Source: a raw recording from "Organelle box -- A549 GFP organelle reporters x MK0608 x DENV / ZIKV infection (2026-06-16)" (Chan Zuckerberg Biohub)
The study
Live human A549 lung adenocarcinoma cells carrying a GFP organelle marker and an mCherry virus reporter are imaged with or without dengue or Zika virus, and with MK-0608 (an inhibitor of viral genome replication) or its solvent DMSO.

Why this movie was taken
It is one of 8 fields of well B1, uninfected with 30 uM MK-0608, a drug-only control; other wells with this marker are uninfected with DMSO, or dengue-infected with either. Top left: GFP-SEC61B (endoplasmic reticulum), a maximum projection that may not span the whole cell depth. Top right: label-free phase, one plane. Bottom left: mCherry pAL40, a dengue infection sensor; from general knowledge, such sensors are anchored in the endoplasmic reticulum and move to the nucleus when cut by viral protease. Bottom right: merge, GFP green, mCherry magenta. Spinning-disk confocal, 0.353 µm per pixel; gamma 0.7, fixed contrast, bright parts can saturate. Only 4 frames, at 0, 6, 12 and 18 h after the first, so cells can move, divide or detach unseen. No correction for bleaching, drift or focus. Time of drug addition is not stated. Fields may overlap. Not chosen for its content; may be uneventful.

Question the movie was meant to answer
Without virus but with the drug, do the cells, the endoplasmic reticulum marker and the sensor's distribution change over 18 h, and how?

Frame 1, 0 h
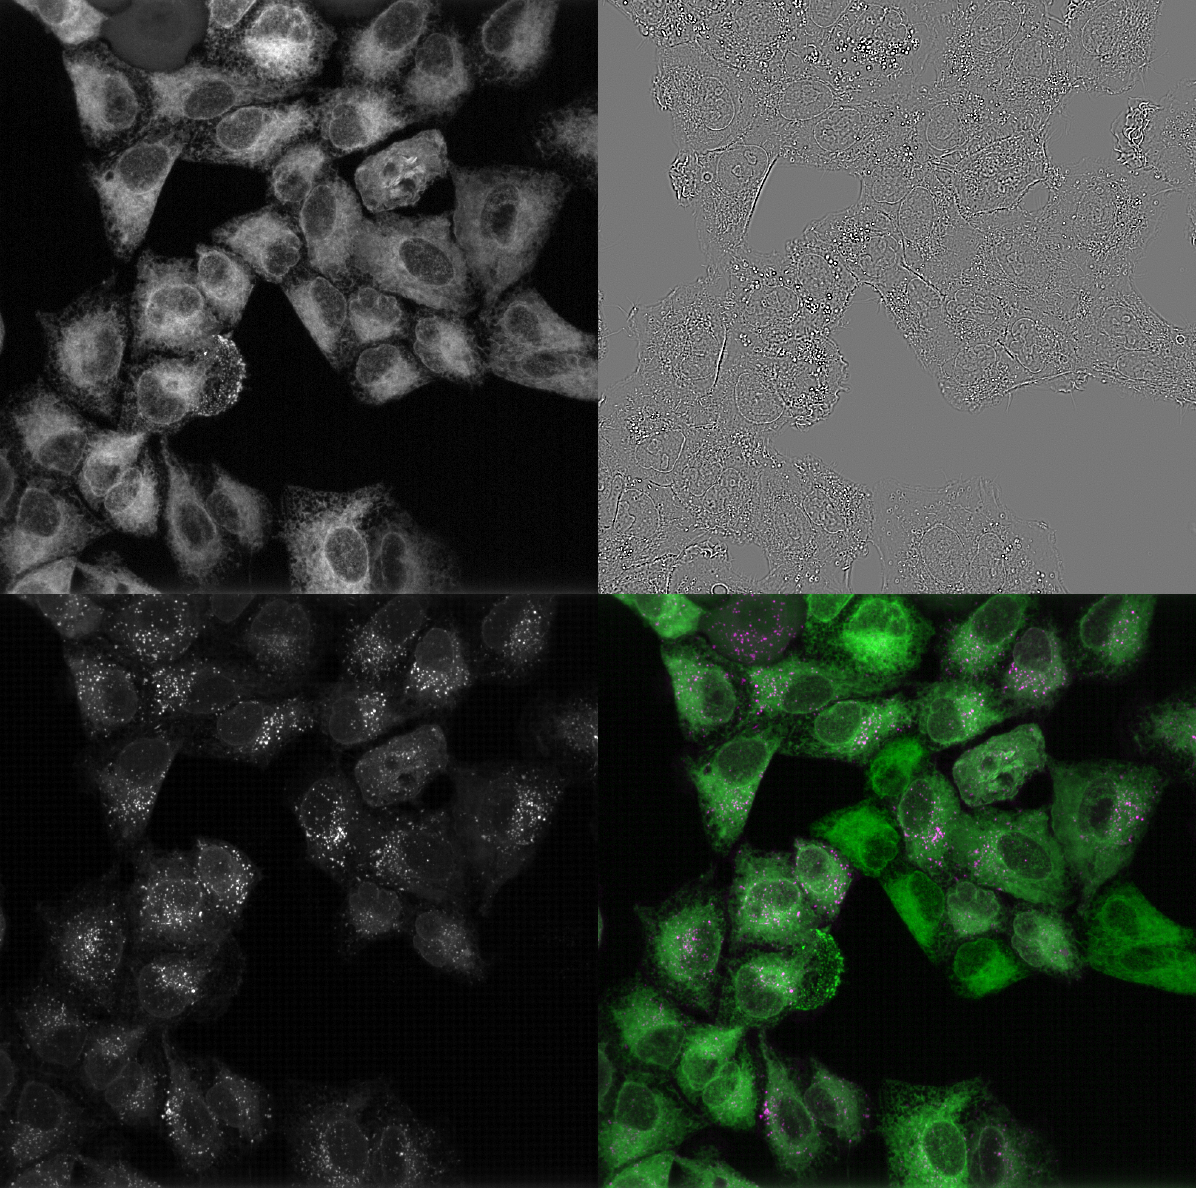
These A549 lung epithelial cells carry GFP-SEC61B, a subunit of the ER protein-translocation channel, so the marker traces the membrane network where secretory and membrane proteins are made. Dengue also builds its replication sites from this membrane. The sensor should stay ER-anchored until viral protease cuts it and releases mCherry to the nucleus, as a published sensor of this kind does (PMC9640912). MK-0608 is a nucleoside analogue aimed at the viral RNA polymerase; with no virus here, any change over 18 h would reflect drug effects, ordinary culture behaviour or imaging.

At the start, most cells are spread and attached in loose islands, leaving about a third of the field open to grow into. Their ER looks intact: dense around the nucleus, lacy toward the periphery, and continuous with a distinct nuclear envelope. The sensor gives a faint ER and nuclear-rim signal plus bright, mostly juxtanuclear puncta, while nuclear interiors stay dim, as expected without cleavage. Those puncta are probably lysosomes, where mCherry resists degradation, though aggregates are possible. Several cells show GFP but almost no sensor, so expression is uneven and those cells cannot report; at least one cell shows the reverse, with sensor puncta but very little ER marker.

A few features differ. One compact cell has coarse, condensed ER around two dark spaces, so it may be stressed or in division. One thin, ruffled margin facing open space carries ER marker in puncta rather than a network, for reasons the movie does not report. Several nuclei are already lobed. All this is present from the outset, and the drug's start time is unknown, so none of it can be credited to the drug.

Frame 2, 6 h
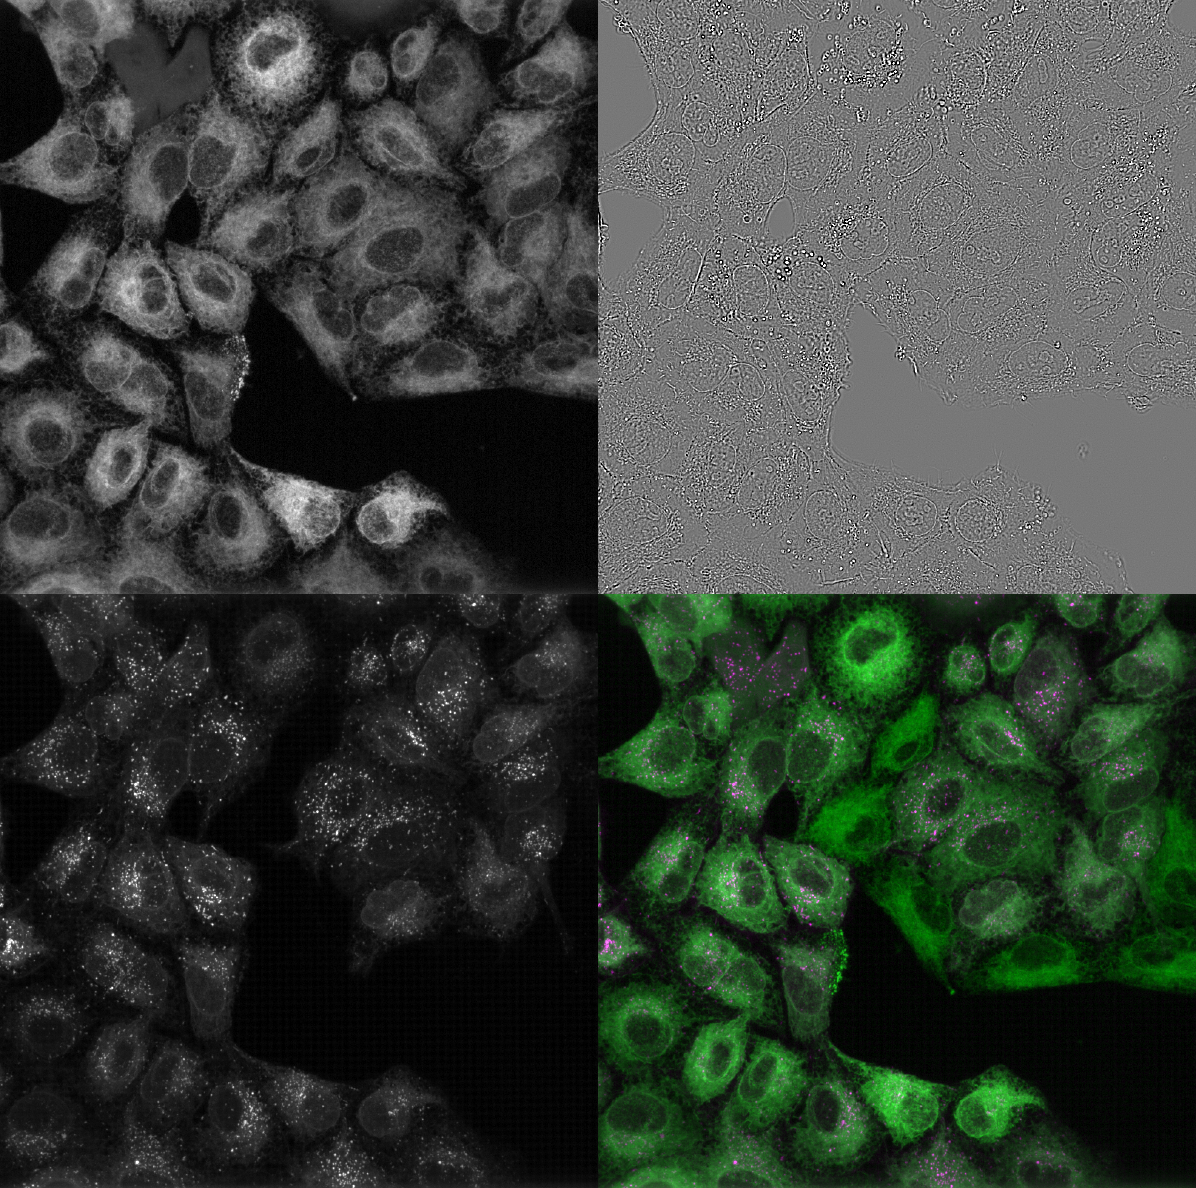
The cells are spreading, migrating and probably proliferating under the drug, and open substrate falls from about a third of the field to under a fifth. Most of this gain is in the upper part of the sheet: neighbouring islands have merged, and the cleft between the upper and left groups is down to a hole of about 150 µm². The large lower opening has shrunk much less, by roughly a fifth, and a curved edge under apparent tension now links two groups along its rim. More nuclei are in view, so division, immigration or both have occurred. Two small, compact cells with sensor puncta now lie side by side where no such pair was seen before, and they are probably recent daughters, though the division itself fell between frames.

ER organisation is largely unchanged, with perinuclear sheets, peripheral lace and clear nuclear envelopes. The sensor stays in puncta and faint ER, and nuclei remain dim, so there is no sign of cleavage without virus. Sensor-poor cells persist near their earlier positions, which fits stable differences in expression. Where one ER-marker-poor cell lay, two now lie together, either by division or by a neighbour moving in.

The compact cell with coarse ER is no longer recognisable; it may have divided, perhaps giving the small pair close to its site, or it may have recovered, moved or detached. The ER-marker puncta now form a narrower crescent along the same free edge.

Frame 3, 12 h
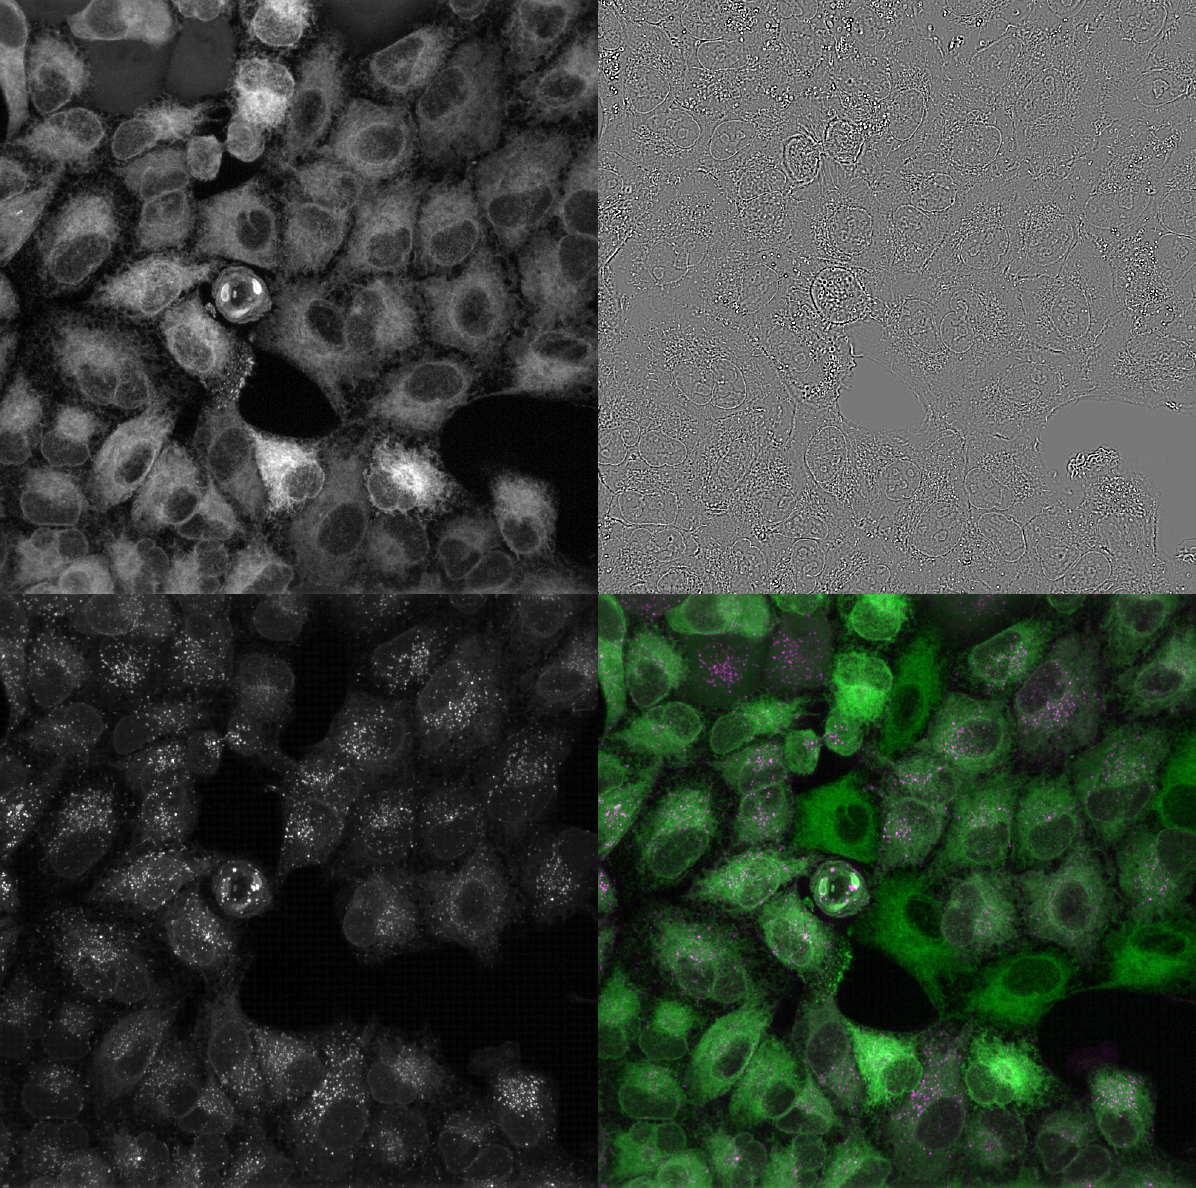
The epithelium keeps closing its gaps and is now visibly dividing under the drug; only about 7% of the field is still open. The small hole between the upper and left groups has been filled, and cells have met across the lower opening, dividing it into a small oval gap and a larger one. Two small rounded cells joined by a thin bridge, with sensor puncta on their facing sides, are probably daughters in late cytokinesis. Fine fibres run from them across a fresh gap of about 130 µm² beside them, so rounding up for division has probably pulled the sheet open there. Proliferation therefore likely contributes to the crowding alongside migration.

One rounded cell is distinctive: its ER marker is massed in bright clumps on opposite sides of a dark central space, inside concentric outer layers, and the sensor follows the same clumps. It could be dying, but dividing cells also round up and rearrange their ER, with membrane gathering around the centrosomes and sheets moving to the periphery (PMC13337110). Its outline is smooth, without blebs or fragments, so mitosis is at least as likely, and one cell cannot implicate the drug.

Elsewhere the ER network and nuclear envelopes look intact, though several nuclei are lobed. The sensor stays in puncta and faint ER, with dim nuclei. Sensor-poor cells persist, as does the ER-marker-poor pair with sensor puncta. The GFP-punctate crescent still lines the free edge, a lasting peripheral structure that has shifted only a few micrometres since the start.

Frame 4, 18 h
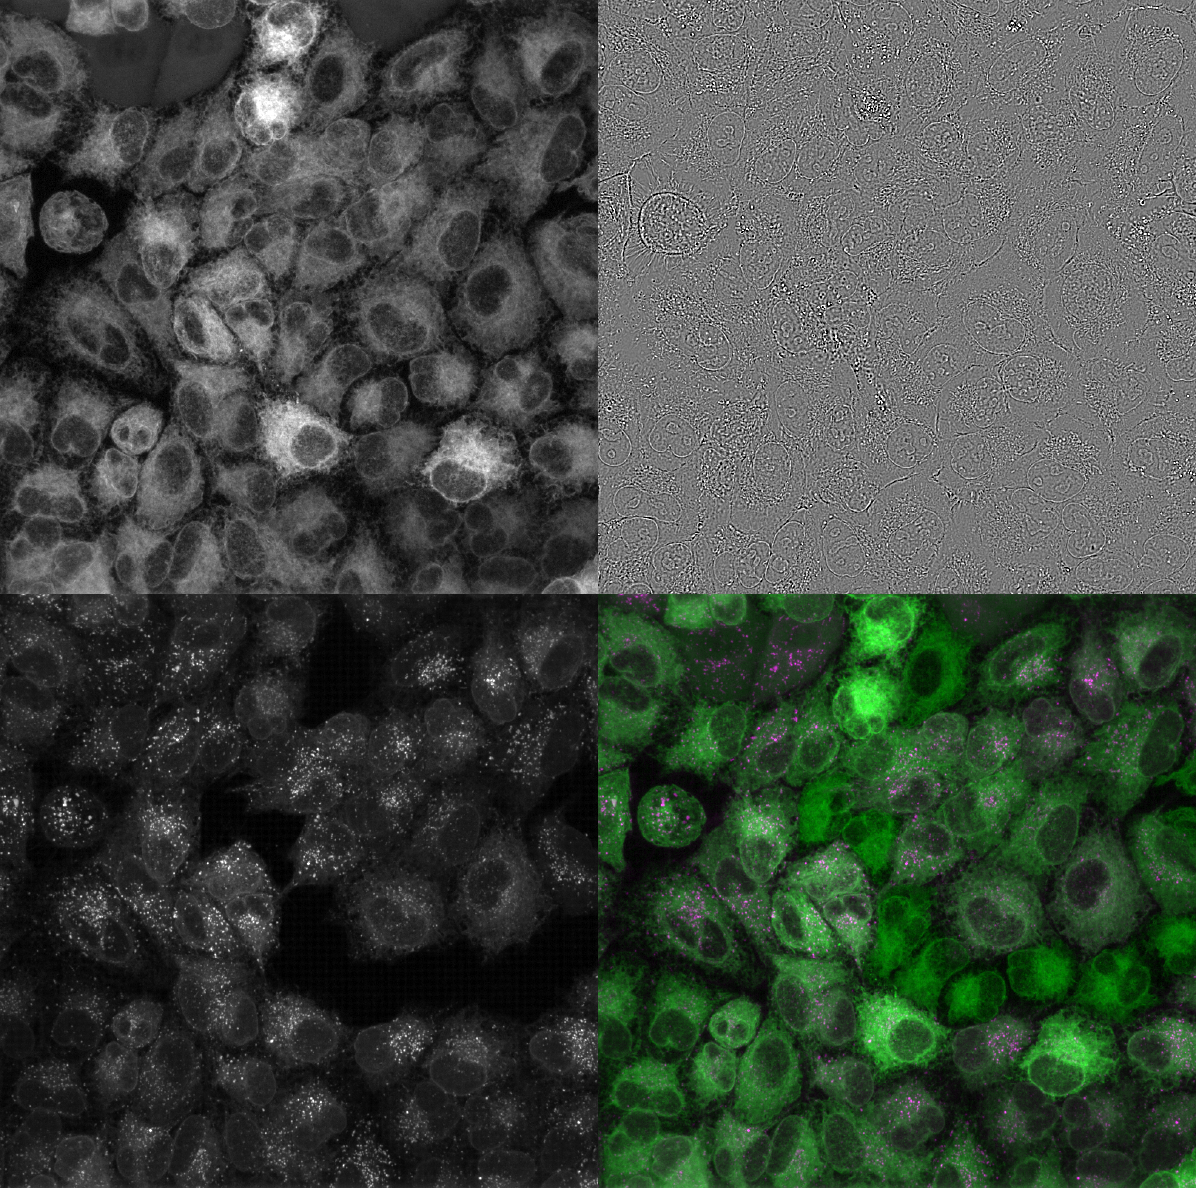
The epithelium has now almost finished closing: both lower openings are gone, only about 2% of the field is open, and the cells are smaller and packed together. By a hand count of nuclei, roughly 40 cells at the start have become more than 70, a rise that combines division with entry from outside. Division clearly helped. Where three large sensor-poor cells bordered the gaps at 12 h, a chain of about six smaller ones now stands, and a separate sensor-poor cell above them has been replaced by two. They probably each divided and passed the missing sensor to their daughters. The late-cytokinesis pair has been replaced by spread neighbours, probably those daughters reattached. A newly rounded cell with radiating retraction fibres, no clear nuclear envelope and scattered sensor puncta is probably in mitosis, though detachment is possible.

The rounded cell with clumped ER is gone. Three crowded cells with intact ER occupy its site, which would fit division and respreading, but it may instead have died and detached. The GFP-punctate crescent has largely vanished with its free edge, leaving only a few specks.

The ER stays reticular and nuclei dim in the sensor channel, so 18 h of imaging with drug alone gives no sign of sensor cleavage. Some cells have lobed or multiple nuclear profiles, as some did at 0 h.

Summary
SEC61B marks the ER, where secretory and membrane proteins enter and where dengue would replicate. The sensor should stay ER-anchored until viral protease releases mCherry to the nucleus (a similar sensor: PMC9640912). Without virus, A549 cells exposed to MK-0608 kept filling their substrate while both reporters kept broadly the same pattern.

At 0 h the cells formed loose islands with reticular ER, clear nuclear envelopes, and sensor in puncta and faint ER. By 6 h the upper islands had merged and a small pair, probably new daughters, had appeared. By 12 h cells had bridged the lower opening, a pair was probably in late cytokinesis, and one rounded cell had clumped ER, either dying or in mitosis. By 18 h the central gaps had closed and the cells were smaller and crowded. One rounded cell with retraction fibres was probably mitotic, and the clumped-ER cell was no longer recognisable. Open substrate fell from about 35% to 18, 7 and 2% of the field, and nuclei rose from roughly 40 to over 70. Migration and probable division together explain the closure. Nuclei stayed dim in the sensor channel throughout.

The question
The movie answers this partly. The cells changed: they spread, probably divided and became crowded. The ER marker stayed reticular with intact nuclear envelopes in most cells, and its typical brightness in cells hardly changed, though brightness varied between cells and a few unusual cells appeared at 0 and 12 h. The sensor stayed in puncta and faint ER, with no evident nuclear accumulation in any frame. Cleavage would have been visible: in a dengue-infected DMSO field, sampled nuclei at 18 h were about five times brighter in sensor than here. Sensor-poor cells cannot report on this.

The drug therefore did not visibly block growth or reorganise the ER. An uninfected DMSO field that began with a similar opening (about 41%) also fell to about 2%, and DMSO fields contain similar rounded coarse-ER cells, lobed nuclei, sensor puncta and mismatched reporters. However, another field of this drug well still had about 16% open at 18 h after starting near 43%, so fields vary and mild slowing is not excluded. With one well per condition and four frames, division and death rates cannot be given.

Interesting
1. Reporter expression seems inherited. Three sensor-poor cells bordering the gaps at 12 h gave way to a chain of about six smaller ones by 18 h, and another was replaced by two. A pair with very little ER marker also stays together from 6 h. This could mean silenced or missing transgenes in clones. Moderately sure; lineages were not followed. Test by frequent imaging, sorting and measuring transgene copies and transcripts.

2. The brightest sensor signal lies in puncta, not the ER network, without virus, and DMSO cells show it too, so it does not need the drug. It could be mCherry surviving in lysosomes after ER turnover, since mCherry is acid-tolerant, resists lysosomal proteases and can accumulate there after being cut from its fusion partner (PMC10085801), or it could be aggregates. The pattern is clear, but its identity is a guess. Test with lysosomal dyes, LAMP1 staining, and autophagy or lysosome inhibitors.

3. Lobed or multiple nuclear profiles are present from 0 h and remain common at 18 h. Because DMSO cells show them too, ordinary A549 variability is the simplest explanation, but failed cytokinesis, mitotic errors or a drug-driven increase are not excluded. Low confidence: projected, overlapping cells can mimic them. Test with DNA and membrane labels in z-stacks, scored blind against DMSO and across drug doses.

